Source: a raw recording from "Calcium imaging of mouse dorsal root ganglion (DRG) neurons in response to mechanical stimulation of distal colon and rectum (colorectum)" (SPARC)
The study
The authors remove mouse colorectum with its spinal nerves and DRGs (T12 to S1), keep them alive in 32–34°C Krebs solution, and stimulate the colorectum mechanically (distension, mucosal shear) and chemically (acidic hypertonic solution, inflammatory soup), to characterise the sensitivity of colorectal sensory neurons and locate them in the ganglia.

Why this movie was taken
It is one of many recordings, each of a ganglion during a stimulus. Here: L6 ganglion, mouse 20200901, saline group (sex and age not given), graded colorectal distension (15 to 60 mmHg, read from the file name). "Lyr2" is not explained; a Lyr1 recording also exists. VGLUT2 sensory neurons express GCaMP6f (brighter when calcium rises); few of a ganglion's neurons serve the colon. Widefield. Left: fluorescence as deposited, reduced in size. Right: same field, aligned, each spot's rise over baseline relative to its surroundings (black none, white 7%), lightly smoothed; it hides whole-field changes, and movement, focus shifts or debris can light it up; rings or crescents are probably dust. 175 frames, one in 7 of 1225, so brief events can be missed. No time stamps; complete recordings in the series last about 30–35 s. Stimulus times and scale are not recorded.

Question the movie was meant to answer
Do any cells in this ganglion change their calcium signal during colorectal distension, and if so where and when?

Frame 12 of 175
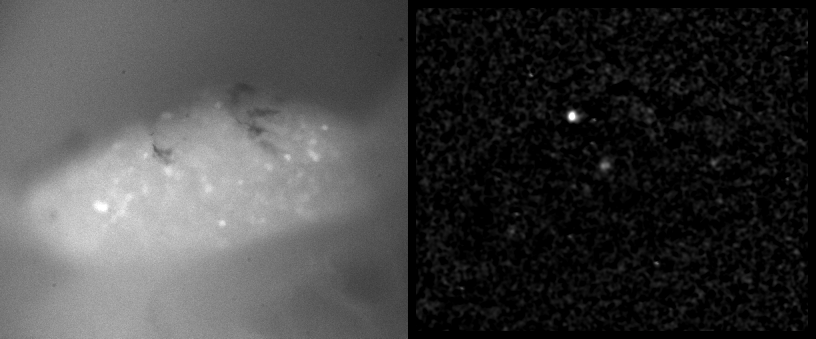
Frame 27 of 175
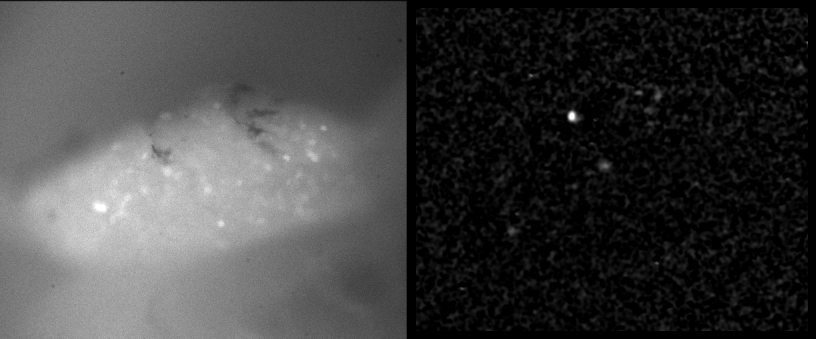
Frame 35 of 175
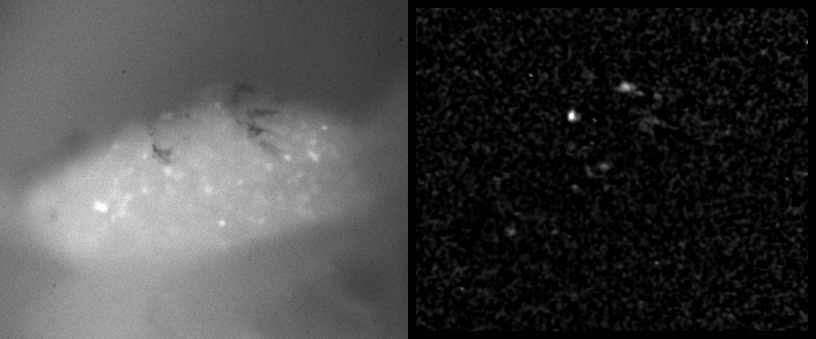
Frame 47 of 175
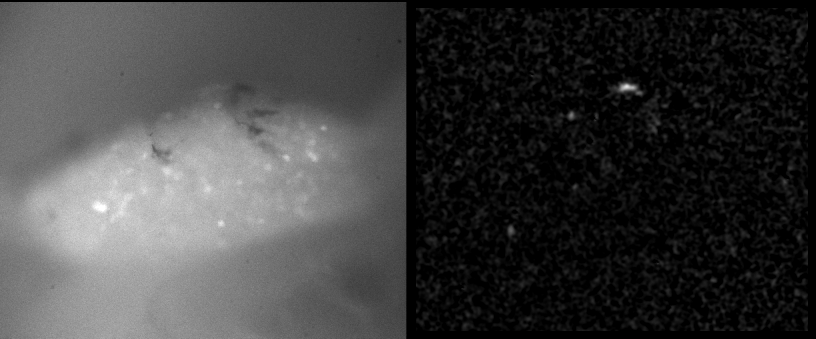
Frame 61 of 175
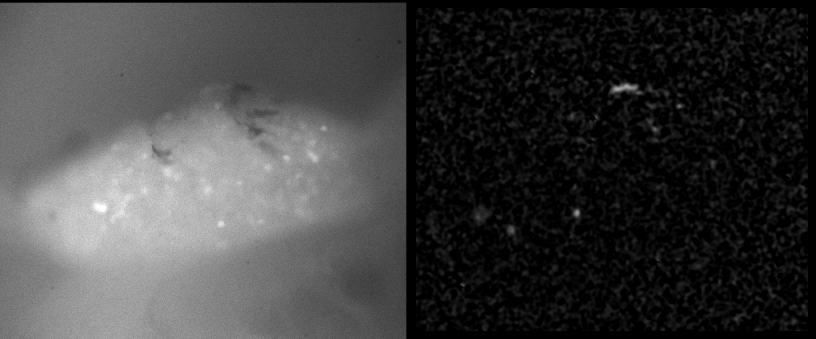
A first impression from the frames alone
The best distension candidate responds most to the smallest step and only weakly to larger ones. The soma reaches the top of the display during the first and smallest ganglion displacement, then gives only faint rises during the later, larger ones. A non-adapting stretch afferent would be expected to fire more at higher pressure. The notes report strong signals at this site in steps 1, 2 and 4 of Lyr1, so the cell is probably not unable to respond. Inference: fatigue or desensitisation of the ending, depletion or block of conduction into the soma, altered gut compliance, or a first bout that was only coincident with the step. Defocus during the larger displacements could also lower the measured peak.

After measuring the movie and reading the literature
One gut neuron quits after the smallest stretch
In one recording of one mouse ganglion, a single sensory neuron brightened strongly at the first and gentlest stretch of the colon and showed no clear response to three stronger ones, although in another recording the same cell responded to two stronger stretches.

Tests that could settle the cause, namely a pressure or wall record, reversed steps and a nerve recording, are not available. What follows concerns one cell in two series.

A neuron on the upper edge of this L6 ganglion responds to 1 of 4 distension steps in Lyr2, the smallest. Dust fixed on the optics shows ganglion displacements of 1, 2, 4 and 10 px. The raw signal rises as step 1 begins, peaks at 13-14% and falls before the step ends. Step changes are +11.0, -5.8, -1.4 and +1.4%; the last is within stimulus-free variation. Injected responses show the limit: a response of a quarter of step 1 could be missed in step 3 and is near the limit in step 4, and about half could be missed in step 2, which rides on the falling tail. The first reader's weak later responses are not established: blips occur in and out of steps (p=0.28, low power).

Defocus is unlikely. Neighbouring somata keep their contrast within 2%, and injected full-size responses survive strong blur in steps 3 and 4. Raw pixels do not saturate, and five ROI choices agree. Sampling one frame in seven cannot hide a 5-s response.

In Lyr1 the same cell responds clearly to 2 of 3 steps that moved the tissue, more strongly to the larger (12.8% and 18.8%). Step 1 there is ambiguous: calcium rises about 3 frames before measurable displacement and does not stand above its flanking gaps. A step that moved the tissue by 0.1 px brought no clear rise. The inverted profile therefore belongs to one series, not to the cell. Tissue position suggests Lyr1 came first, while brightness suggests the reverse.

My best guess is temporary loss of response after a strong first bout (45%). Local unloading of the ending (25%) and a coincident spontaneous bout (20%) remain; the raised signal before step 1 and the early Lyr1 rise favour coincidence. Ending, axon and soma entry cannot be separated.

None of 5 other movies repeats it in a clear cell, and only 3 can test it. In L6 20200609, 2 of 18 selected spots are largest at step 1, both weak; in T13, 0 of 4, though 1 of 4 drops below half at step 4. These are selected spots, not rates.

The source defines classes responding to all four pressures or the upper three; this profile fits neither, and I found no run-down there, with figures unavailable. Whole-nerve run-down with repeated colonic distension is published (PMC4220011). What remains is a single-cell example of a known kind.

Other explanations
1. Local mechanical unloading of the ending (wall contraction, relaxation, fluid shift), about 25%. For: the cell can respond to large displacement in Lyr1. Against: ganglion movement grew with each Lyr2 step. Untested: no pressure or wall record.
2. A spontaneous or contraction-driven bout that coincided with step 1, about 20%. For: raised pre-step signal; blips unrelated to steps; the early Lyr1 rise before displacement. Against: onset near displacement in Lyr2 and at Lyr1 steps 2 and 4.
3. Conduction failure into the soma or depolarisation block: a sub-case of the best guess, not separable by somatic calcium.
4. Defocus or motion hiding later responses, under 5%. A partial response up to about 25% (steps 3, 4) or 50% (step 2) remains possible.
5. Display saturation, bleaching, ROI choice or alignment: rejected.
6. Sustained calcium ceiling: rejected, signal is at floor before steps 3 and 4.
7. Pressure order not ascending: under 5%, from displacement and the source's listed order, but not recorded for this file.

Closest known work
Nearest: PMC4220011 (opened). Whole-nerve mouse colonic splanchnic recordings; second and third 80 mmHg distensions give smaller peaks, stabilising by the fourth to sixth, worse without NaV1.9. Same: response loss over successive distensions. Differs: whole nerve, 60-s stimuli 9-10 min apart, constant pressure, partial loss; here one soma, 5-s steps under about 2 s apart (inferred from frame counts), rising pressure. What is left as new is one single-soma example of near-complete loss under rising steps, with the same cell responsive in another series.
PMC6513768 (passages opened): same laboratory, L6 GCaMP6f, same steps, threshold classes; no such profile in passages read.
PMC7991386 (opened): source.
PMC9847955 (passages opened): spikes can fail at DRG T-junctions; bears on mechanism only.
PMC4686302 (not opened): C-fibre propagation model; a lead only.

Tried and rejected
Phase correlation on the left panel gave near-zero shifts (deposited stack probably already aligned), so dust and black borders were used. Defocus, motion, bleaching, raw saturation, ROI choice and realignment tested and rejected as causes. Step-locking of late blips tested, not found. Injection control and sham windows set the detection limit. The first version called Lyr1 simply 'graded' over three steps; its step 1 is now marked ambiguous. Its start was set at frame 17, then 15, then 17. Many automatic peaks were dust or margin spots. T12 20200623 could not be timed. Nine title-and-abstract searches listed no single-soma inverse profile.
Data preparation: keeping 1 frame in 7 (about 0.2 s apart, inferred) can miss brief events but not a 5-s response; size reduction could blend the adjacent resting soma (170,116), but that soma is nearly constant; the display's clipping exaggerates nothing in the raw traces used.

